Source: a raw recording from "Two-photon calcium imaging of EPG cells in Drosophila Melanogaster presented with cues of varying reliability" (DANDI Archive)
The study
The authors image EPG neurons, the head-direction (compass) cells of the Drosophila central complex, in head-fixed flies walking on an air-supported ball with visual and/or wind cues. They ask how cue reliability shapes the head-direction signal, and how cues are combined and learned.

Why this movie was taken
It is one of many recordings, not chosen for its content. Adult female fly 68 (60D05/GCaMP7f) sees a bright stripe rotating in open loop, regardless of its turns; stripe speed, direction and position are not in the file. GCaMP7f brightens with calcium, a proxy for activity. The protocerebral bridge, a row of glomeruli, runs across the frame; each half maps the full circle of directions. Top: two-photon fluorescence. Bottom: rise above each pixel's 20th percentile in this clip, more smoothed; leftover brain movement also shows there. Each frame averages 12 planes and two volumes, so depth is lost. 138 frames, 0 to 29.88 s, about 0.22 s apart; motion-corrected in plane, bleaching uncorrected, scale unknown, possibly mirrored. Cumulative ball heading: 0° at 0 s, -51° at 5 s, nearly constant to 8 s, -172° at 15 s, -287° at 21 s, -421° at 27 s.

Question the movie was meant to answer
How does EPG activity across the bridge behave over time while a bright stripe rotates independently of the fly's turning?

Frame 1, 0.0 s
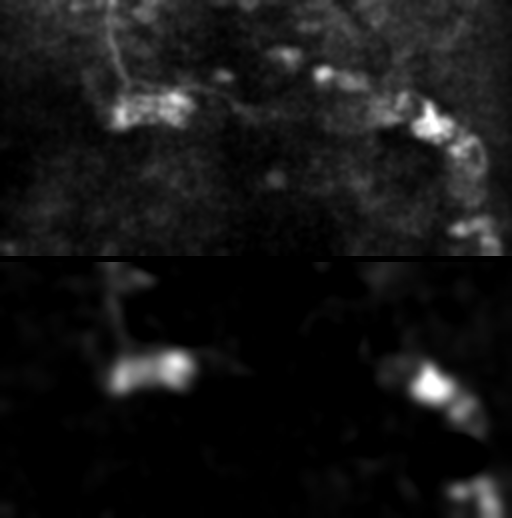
EPG neurons are the fly's compass cells. From other work, each takes input in one wedge of the ellipsoid body and sends its axon to one glomerulus of the protocerebral bridge. Local excitatory loops and broad inhibition, partly from Delta7 cells in the bridge, let one bump of activity win in the ellipsoid body, and the projections copy it into each half of the bridge. Turning signals, carried by PEN cells, shift the bump, while ring neurons pin it to visual landmarks through plastic inhibitory synapses. Here the stripe ignores the fly's turns, so vision and self-motion can disagree, and bump movement can be compared with the fly's turning.

Now the network holds a localised signal in both halves, as the two copies predict. In one half, two adjoining patches are raised; in the other, one mid-to-lateral glomerulus is strongest, with a weaker lateral neighbour. A separate rise at that half's far end could be the bump's flank wrapping around the circular map, a second active site, or residual brain motion. Medial spots are bright in raw fluorescence but not raised above baseline, so brightness alone is not activity. A thin neurite reaching the active patches is faintly raised too, probably belonging to active EPG cells. One frame cannot show whether the bump is moving.

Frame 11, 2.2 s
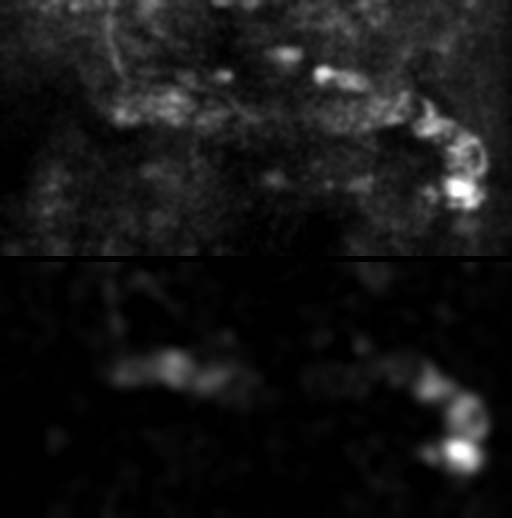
The compass bump moves around its circular map, and both copies shift the same way along the bridge, as a shared ellipsoid-body signal predicts. In the half with the strongest glomerulus, that peak stays strong to about 1.7 s. By 1.1 s its lateral neighbours are rising, and by 2.2 s the glomerulus two places lateral dominates while the old peak fades. In the other half, the lateral patch dims as a medial neighbour comes on. Activity there ends up weak, so the copies differ in strength.

From other work, one glomerulus spans about 45° (PMC5440168), so the peak moved roughly 90°, although the broader bump moved only about 65° in each half. The fly turns only about 12° in this time, so its own turning accounts for little of the shift and the stripe probably pulls the bump. The far-end rise vanished within 0.2 s while the main peak stayed. That is faster than GCaMP7f should decay from strong activity, so brain motion is its likeliest cause.

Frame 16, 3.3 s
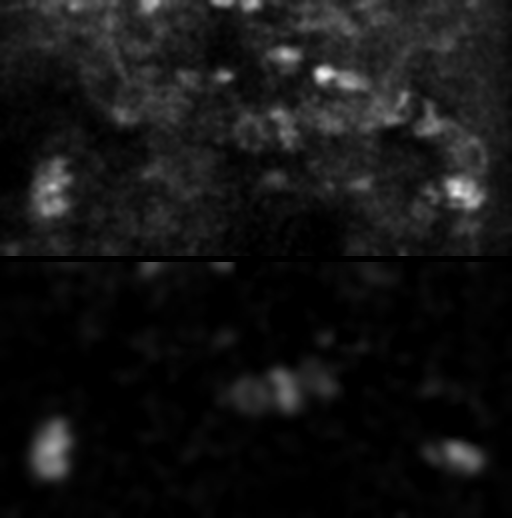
The compass bump keeps moving the same way and now crosses the seam of its circular map. The most lateral active glomerulus in the stronger half holds until about 2.8 s while its medial neighbours fade, and activity in the other half creeps toward the midline. By 3.1 s, glomeruli on both sides of the midline and the opposite half's lateral end have risen; by 3.3 s that end is strongest and the old peak has dimmed.

These scattered sites are best read as one bump copied twice: each half's medial and lateral ends represent neighbouring directions, so activity leaving one end re-enters at the other. Two competing bumps are less likely, because lateral and midline sites rise together. The plateau and quick handover suggest uneven drift, although calcium decay may prolong the old peak. The bump moves about 90° while the fly turns less than 10°, so the stripe is the likelier driver. Compact rises at the tissue's edge start as the seam glomeruli switch on, and are more probably cell bodies of EPG cells tuned to this direction than brain motion.

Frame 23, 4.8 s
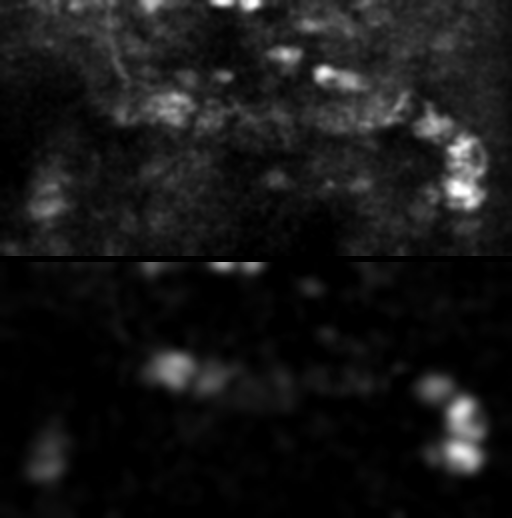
The compass bump stops at the seam of its map, then reverses. From 3.3 to 3.9 s it stays near the seam, with the lateral end of the weaker half even brightening. By 4.4 s that end is dimming and the other half's lateral end has flared; by 4.8 s the next two glomeruli toward the midline have joined it. Meanwhile, the weaker half's activity leaves its medial glomeruli and settles one to three places more laterally. Both copies thus retrace their path together, by roughly 80°. Continued forward travel fits poorly, since activity does not advance from the weaker half's lateral end.

The fading end probably includes residual calcium as well as current firing. The fly turns about 30° in this interval, after hardly turning before 3 s, so turn-driven PEN input may help to start the reversal. The bump moves more than the fly turns, so the stripe, or conflict between the two inputs, probably contributes. The stronger half's brightening probably reflects greater EPG drive, but the copies remain unequal.

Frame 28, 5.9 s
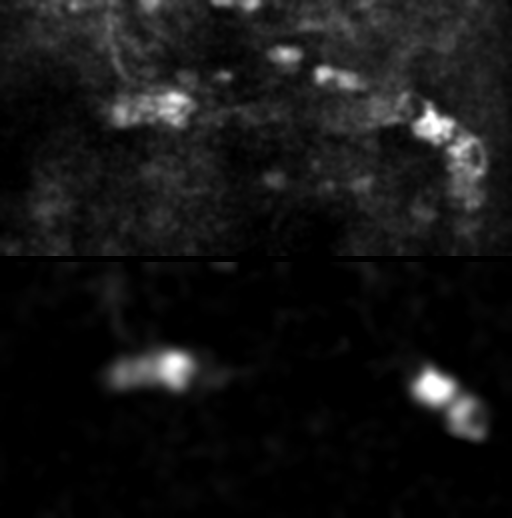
The compass bump continues its reversed path, then slows and settles into one compact site in each half of the bridge. By 5.2 s the opposite lateral end has nearly lost its activity, so the split across the seam has resolved. In the half with the bright lateral cluster, its most lateral glomerulus fades, the next peaks around 5.0 to 5.2 s and then dims, and the third toward the midline dominates from about 5.5 s. In the other half, the main glomerulus brightens and holds the peak while its flank moves from the medial to the lateral neighbour. The two copies shift together, by about 60°, or a little over one glomerulus.

Ball heading is nearly constant from 5 s, so sustained turn-driven PEN input explains this poorly. Stripe-driven ring-neuron inhibition is the likelier cause, though internal drift remains possible without the stripe's position. The narrowing and brightening suggest that recurrent excitation and broad inhibition are favouring one direction; the copies are also less unequal than before.

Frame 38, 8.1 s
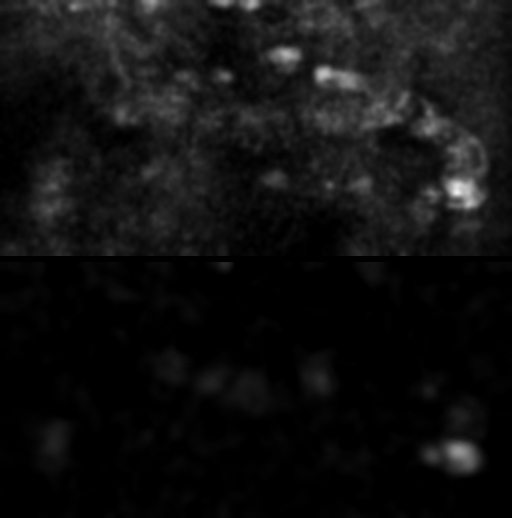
The compass bump turns round again, heading back toward the seam of its map while losing strength. Until about 6.5 s the same glomerulus leads in each half. In the stronger half, activity then spreads to the lateral end, which rivals the former peak by 7.4 s and is the only strong site by 8.1 s. In the other half, the lateral flank fades as the medial neighbour rises. The copies shift together, roughly 90° in the stronger half. Faint rises by the midline and at the opposite lateral end repeat the pattern of the earlier seam crossing, supporting one wrapping bump, though they are barely above background.

With ball heading nearly constant, the stripe probably pulls the bump, though internal drift is possible. Both copies dim from about 7 s and fall sharply after 7.6 s, suggesting weaker EPG drive across the ring. In other work, the EPG bump is stronger when flies turn faster (PMC5440168), but here turning had already stopped by 5 s, so it does not time the fall. A change in forward walking, a weakened visual drive, or more weakly labelled glomeruli near the seam are alternatives.

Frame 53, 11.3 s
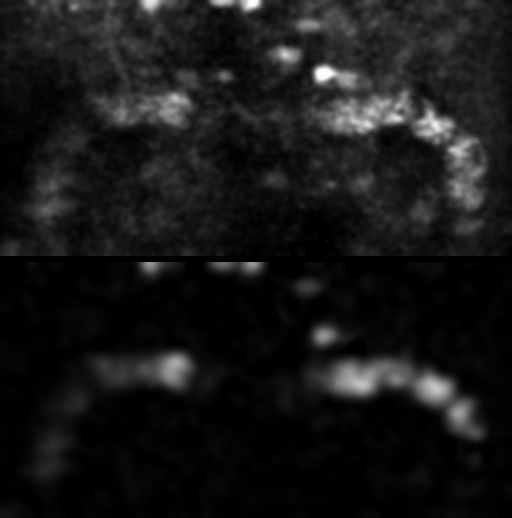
The compass bump crosses the seam, pauses and turns back, then spreads over an unusually wide part of its map. By 9.2 s the weaker half's lateral end and the midline glomeruli brighten together while the opposite lateral end dims, supporting one wrapping bump. From 9.6 to 10.3 s that balance reverses. By 10.9 s the next glomerulus toward the midline has lit in the stronger half, but a separate mid-medial site has also risen, with little activity between them. By 11.3 s the gap has filled, leaving about four glomeruli active, while the other half's strongest site is also mid-medial.

A smooth shift of a narrow bump does not explain this. The network may be recruiting a second site, although fast movement blurred by averaging and calcium decay could contribute. The fly turns only about 10° from 8 to 10 s, then starts to turn steadily, by 36° in the next second. The second site appears just as this turning begins, so new PEN drive in conflict with the stripe is a plausible trigger. The signal strengthens at the same time, as expected from other work in which the EPG bump is stronger during faster turns (PMC5440168).

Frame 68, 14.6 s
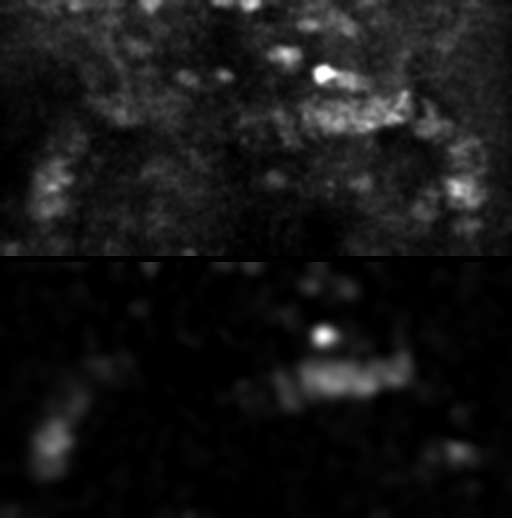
The compass network first merges its spread activity into one strong bump, then moves it and loses drive. By 11.8 to 12.4 s the stronger half peaks between the two earlier sites, which favours their merging over a lasting second bump. Activity then leans toward the midline there while the other copy slides laterally, and by 14.6 s its lateral end leads. The copies thus travel together, roughly 120°, much of it between 13.3 and 14.0 s. A lateral site rises in the stronger half from 13.1 s and outlasts the glomeruli between; it may be the bump's flank wrapping round the map or a weak second site.

The fly turns about 60° in this interval, but its turning slows from about 30°/s to 10°/s as the bump makes its fast shift, so PEN drive explains that step poorly and the stripe probably pulls too. Both copies fall sharply from 13.5 to 14.0 s, suggesting a ring-wide loss of excitation, perhaps through the slower turning or conflicting input. A compact spot beside the bridge dims, then brightens from about 12.4 s, following the medial glomeruli of the stronger half, so it is probably the cell body or a process of an EPG cell.

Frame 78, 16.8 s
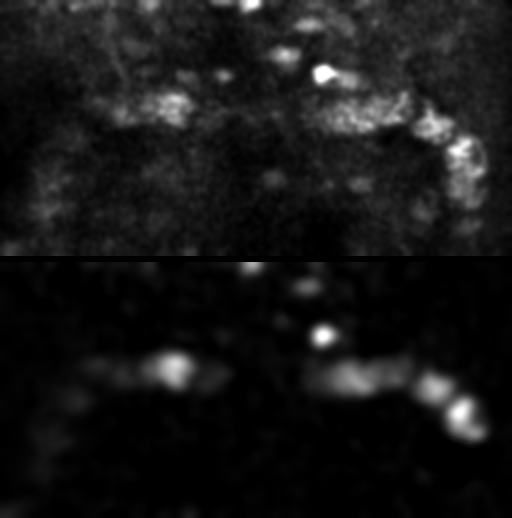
The compass network first sharpens into one bump, then splits and hands over to a distant direction. By 15.0 to 15.3 s the weaker half's lateral end is strong, while the other copy narrows onto glomeruli beside the midline. From 15.7 s both copies turn back: activity leaves the midline and, more faintly, spreads inward from the opposite lateral end. Meanwhile a lateral site in the stronger half grows and shifts inward. By 16.8 s it leads, beside the fading former peak, as a mid-medial site flares in the weaker half.

This looks more like competing sites than smooth drift. The lateral site was faintest when the bump was nearest the midline, which favours a weak second site over a wrapped flank. The fly turns about 30° between 15 and 16 s, as the bump turns back, but then almost stops while the new site takes over. Turning could therefore contribute to the turn back but hardly to the handover, which stripe-driven disinhibition of new EPG cells explains better. The compact spot dims and recovers with the neighbouring glomeruli, supporting an EPG cell body or process.

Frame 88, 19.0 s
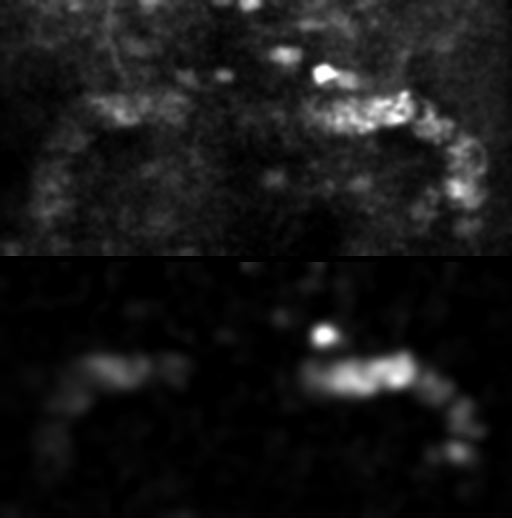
The compass bump that took over at the distant direction now travels back as a continuous wave and rejoins the region it had displaced. In the stronger half, the lead passes inward: the next glomerulus toward the midline leads from 17.2 to 17.9 s, then hands over by 18.3 s to the neighbouring medial pair, which stays strong. The other copy slides laterally by one to two glomeruli, but fades. The matching direction, very roughly 90°, fits one ring-wide bump; the unequal strengths remain unexplained.

The new site therefore won only briefly before moving. The fly turns only about 5° up to 18 s, while the bump already moves inward, and then about 54° in the next second. The first steps therefore need the stripe or internal drift, while turn-driven PEN input could add to the last. The bump stays broad, and the stronger half's lateral end rises at 19.0 s, either a wrapped flank or another second site. The compact spot again dims and recovers with the medial glomeruli, supporting an EPG cell body or process.

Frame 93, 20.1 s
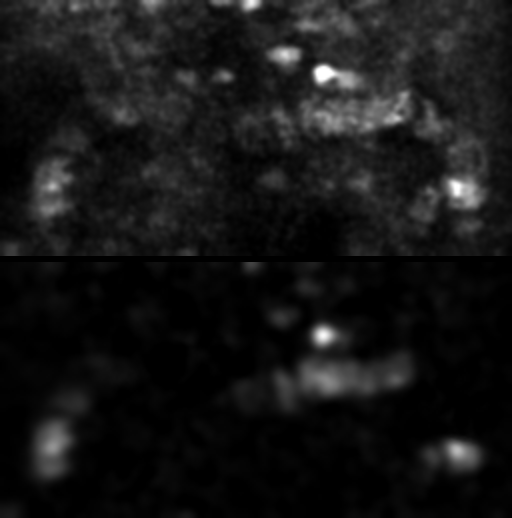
The compass bump keeps moving the way it was, and is now wrapping across the seam of its map. In the half that was stronger, the medial pair fades and the lead passes inward by about one glomerulus by 19.8 s, with faint activity reaching the midline by 20.1 s. In the other half, the mid-medial glomeruli fade as the lateral end rises from 19.2 s and dominates from 19.6 s. The first half's lateral end also strengthens to about 19.8 s, while the glomeruli between it and the medial group fall silent. That rise may be a wrapped flank, since both lateral ends brighten as the bump nears the seam, or a second site like the one before 15 s.

The second copy seems to fade across rather than slide, its intermediate glomerulus staying weak, so the copies differ in apparent shift. The fly turns only about 6° here while the bump moves roughly 70°, so turn-driven PEN input can explain little of the shift and the stripe probably drives it.

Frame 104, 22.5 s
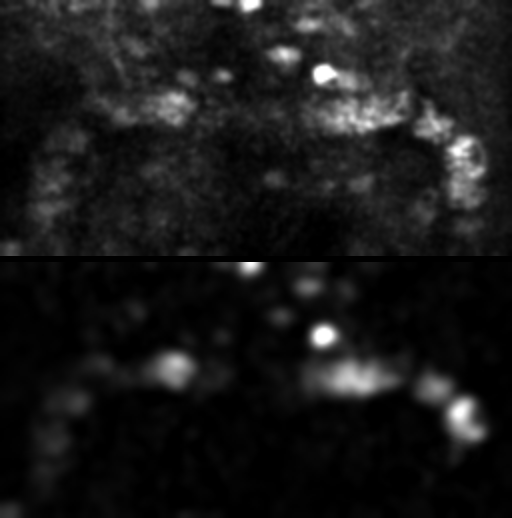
The compass bump completes its move to the seam, turns back within about half a second, then faces a second active site. By 20.9 s the glomeruli at the midline and the opposite lateral end lead as the stronger half's medial pair fades. By 21.6 s that pair has recovered, and at 22.0 s it dominates while both seam ends dim.

Meanwhile the stronger half's lateral site disappears at 20.9 s, exactly when the bump is nearest the midline, which favours a second site over a wrapped flank. It returns from 21.4 s, shifts inward and is very strong by 22.5 s, when a mid-medial site flares in the other half. Matching changes in both copies suggest EPG competition across the ring, incompletely suppressed by inhibition.

Similar broad or split states at about 11.3 and 16.8 s hint at a recurring input roughly every 5.6 s, possibly the stripe. The fly turns about 60° here and keeps its direction from second to second, so its turning cannot simply explain the reversal.

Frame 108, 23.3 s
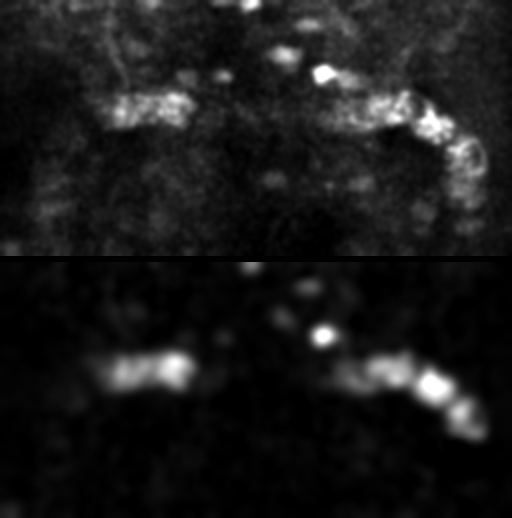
The compass network resolves the two-site conflict by filling in the directions between them. In the stronger half, the glomerulus just inward of the lateral site brightens from 22.7 s, and the next one toward the midline follows by 23.1 s, as both the lateral site and the old medial group dim. By 23.3 s the intermediate glomerulus leads. In the other half, the mid-medial glomerulus stays strong, its lateral neighbour joins it and the faint lateral activity disappears, as expected if the medial flank is being lost from both copies.

This resembles the merging after 11.3 s: local excitation probably recruits EPG cells between the sites while broad inhibition suppresses the edges. The new site may instead simply be travelling inward by about 45° while the old one decays, with lingering calcium making that look like merging. The fly turns about 30° here, so turn-driven PEN input may help, but the stripe could also contribute. The two copies are now more equal in strength.

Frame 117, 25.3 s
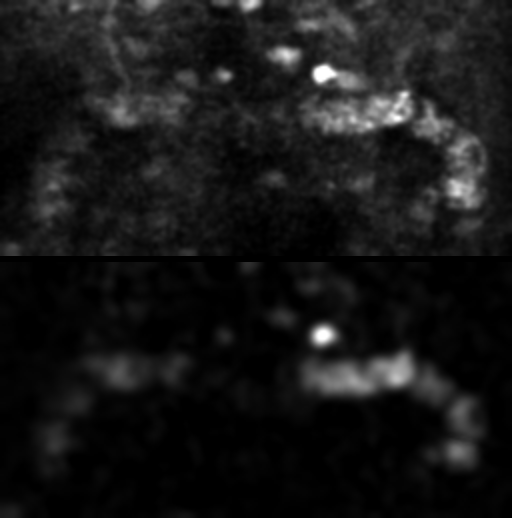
The compass network briefly consolidates into one strong bump, then shifts it toward the seam while it broadens and loses drive. Until 24.0 s the intermediate glomerulus leads in the stronger half, as its lateral neighbour dims and its medial neighbour brightens. By 24.4 s that medial neighbour leads, and by 25.3 s activity extends almost to the midline. The other copy slides laterally, then fades, with faint activity at its lateral end. This continued travel favours the moving-site reading I raised at 23.3 s over simple merging.

The fly turns about 25° up to 24.0 s, while the bump's centre hardly moves, and then only about 10° while the bump shifts by roughly 75°. Turn-driven PEN input therefore fits the timing poorly, and the stripe is the likelier driver of the shift.

From 24.4 s the stronger half's lateral activity recovers, and it moves outward by 25.3 s as the glomerulus between dims. It may be a wrapped flank or a new second site. Both copies weaken, suggesting less EPG drive or weaker suppression of competing directions spreading activity thinly.

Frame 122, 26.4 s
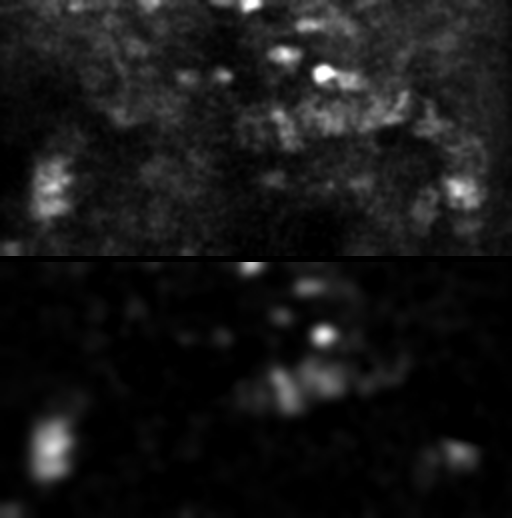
The compass bump continues to the seam of its map and settles there, narrowing as it arrives. In the formerly stronger half, the broad medial band loses its outer glomeruli first, while a glomerulus closer to the midline rises from 25.7 s and matches its neighbour by 26.4 s. In the other half, the old sites fade by 25.7 s and the lateral end brightens steadily to become the strongest in the bridge, so the stronger copy has switched sides.

The first half's lateral activity also retreats to its outermost glomerulus, which peaks near 25.7 s and then weakens somewhat as the bump nears the midline. That decline fits a residual second site rather better than a wrapped flank, which should grow.

The fly turns only about 15° here, far less than the roughly 80° the bump moves. Seam visits near 4.0, 9.4, 15.3, 20.9 and now 26.4 s are strikingly regular, unlike the fly's turning. That strengthens the case for a periodic input, probably the stripe, though its position remains unknown.

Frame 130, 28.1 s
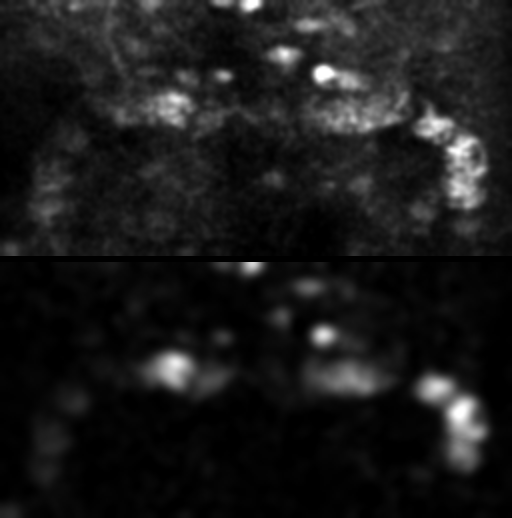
The compass bump pauses at its seam, turns back, then loses the lead to a distant direction. Until 27.3 s the midline glomeruli and the opposite lateral end hold the activity. The adjoining medial group then revives and peaks at about 27.7 s, while in the other half faint activity spreads inward as the lateral end fades. Meanwhile the first half's lateral site expands inward across about three glomeruli and leads by 28.1 s, as a mid-medial site flares in the other half.

That lateral site was faintest at 26.6 to 27.0 s, when the bump was nearest the midline, which strengthens the case for a weak second site over a wrapped flank. Matching handovers in both copies suggest EPG cells competing across the ring, with inhibition slow to suppress the loser; lingering calcium may exaggerate the overlap.

Similar splits near 11, 16.8, 22.5 and now 28.1 s strengthen the case for a periodic input. The rotating stripe, acting through ring neurons, is the likely source, though its position and the fly's turning after 27 s remain unknown.

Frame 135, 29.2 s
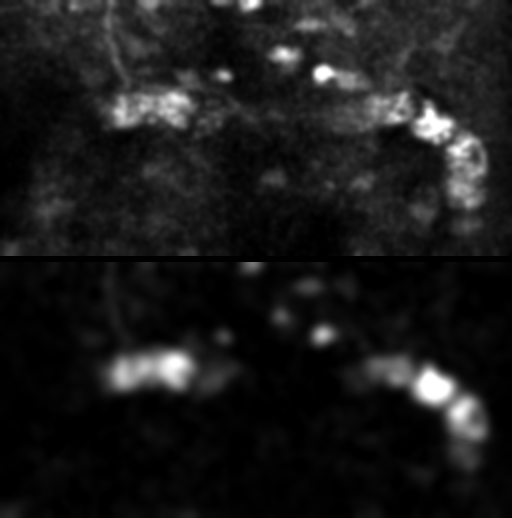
The compass network settles its two-site conflict in favour of the new direction, then moves that bump back toward the region it displaced. In the half with the lateral cluster, the old medial group fades almost completely by 28.8 s, while the cluster briefly leans outward. Only at 29.0 s does its innermost glomerulus surge into the lead, as the outermost dims and the next one toward the midline lights. In the other half, the mid-medial glomerulus gains a lateral partner and the faint lateral-end activity disappears. The two copies thus shift together, by roughly 45°.

Because the old site died before this inward step, broad inhibition probably silenced it first; here a moving winner fits better than the merging I considered at 23.3 s. The sequence recurs about 5.6 s later, fitting periodic stripe drive, though turn-driven PEN input is unresolved.

A thin neurite brightens with the newly recruited glomerulus it approaches, supporting its identity as an EPG process.

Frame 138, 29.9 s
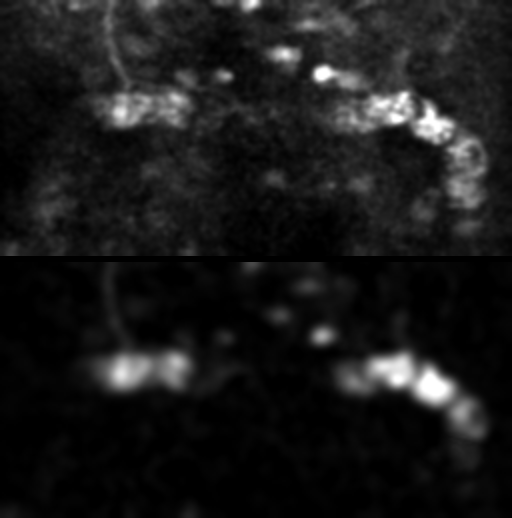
The compass bump travels on smoothly as a single wave, with no competing site. In the half with the lateral cluster, the leading glomerulus stays strong while its lateral neighbour dims. The next glomerulus toward the midline brightens steadily until it nearly matches the leader, and the one beyond it rises from 29.7 s. In the other half, the medial member of the pair weakens, so the lateral one leads by 29.9 s. Both copies thus shift the same way by about half to one glomerulus (very roughly 20 to 45°). Thin neurites in both halves brighten with the gaining glomeruli they approach, as expected of EPG processes.

Turning at the earlier average rate would give only about 15°, but heading after 27 s is not given, so PEN drive may contribute. The state resembles that near 24 s, one 5.6 s cycle earlier. Over the whole clip, the bump therefore follows a repeating sequence of travel, seam visit and handover, better explained by the stripe than by the fly's net turning, although stripe position is needed to test this.

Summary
EPG cells hold heading as one activity bump in a ring, held together by local excitation and broad inhibition. Their axons copy it into each half of the bridge, and the two copies shifted together throughout. The bump followed a rhythm of about 5.7 s from the start, reaching its map's seam near 4.1, 9.4, 15.3, 20.9 and 26.8 s. In the first two cycles it travelled outward in one half, reached the seam and turned back; after the first visit it retraced to a compact state by 5.9 s.

At about 11.3 s activity spread over a wide part of the map, then merged into one bump. Each later cycle ran as inward travel, arrival at the seam, a brief turn back, then handover to a lateral site (16.8, 22.5 and 28.1 s). That site moved inward to restart the cycle, as at 29.9 s. On a circular map the handover may continue the inward travel past the seam, so my "distant direction" may partly be a forward jump. Total EPG signal fell around every approach to the seam and was lowest at about 8.3 s; seam glomeruli may also be labelled more weakly.

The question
The movie answers partly. It clearly describes EPG behaviour: a mostly single, twice-copied bump moves, stalls, reverses and sometimes splits, on a regular rhythm. The fly's turning does not set that rhythm. It made only about one net turn between 8 and 27 s, and the bump moved about 90° from 5.9 to 8.1 s with no turning, about 70° from 19.0 to 20.1 s with 6°, and about 75° from 24.4 to 25.3 s with less than 10°. In two other open-loop recordings of this fly, which turned little, the bump circled about every 1.9 s, a third of this period. That fits an imposed stripe speed that differs between recordings, with the rotating stripe acting through ring neurons. The movie cannot show that the bump follows the stripe, because stripe position is missing.

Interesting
1. At handovers a second site grows before the old one fades. Visual disinhibition may outrun recurrent inhibition, or the stripe may pass behind the fly, where other work assumes it cannot be seen (PMC9729112). The overlap is fairly certain; its cause is not, since calcium decay and averaging exaggerate it. Faster ellipsoid-body imaging aligned to the stripe, with Delta7 silencing, would test this.

2. Before about 10 s the bump approached the seam by outward travel in one half; from about 12 s, by inward travel. The fly began turning steadily at about 10 s, just as the pattern changed, so turn-driven PEN input combined with the stripe may have changed the path. A stripe reversal is possible but would have had to leave the timing of seam visits intact. I am fairly confident of the change, but not of its cause. The stimulus log, then trials comparing still and turning flies, would separate these.

3. The two copies are often unequal, and the stronger one can switch sides, as at 26.4 s. Such switches recur when the bump is at the seam, so they may reflect which glomeruli are brightly labelled or in depth, rather than turn-related input to one half. Confidence is low. A second reference fluorophore and finely sampled turning would test it.

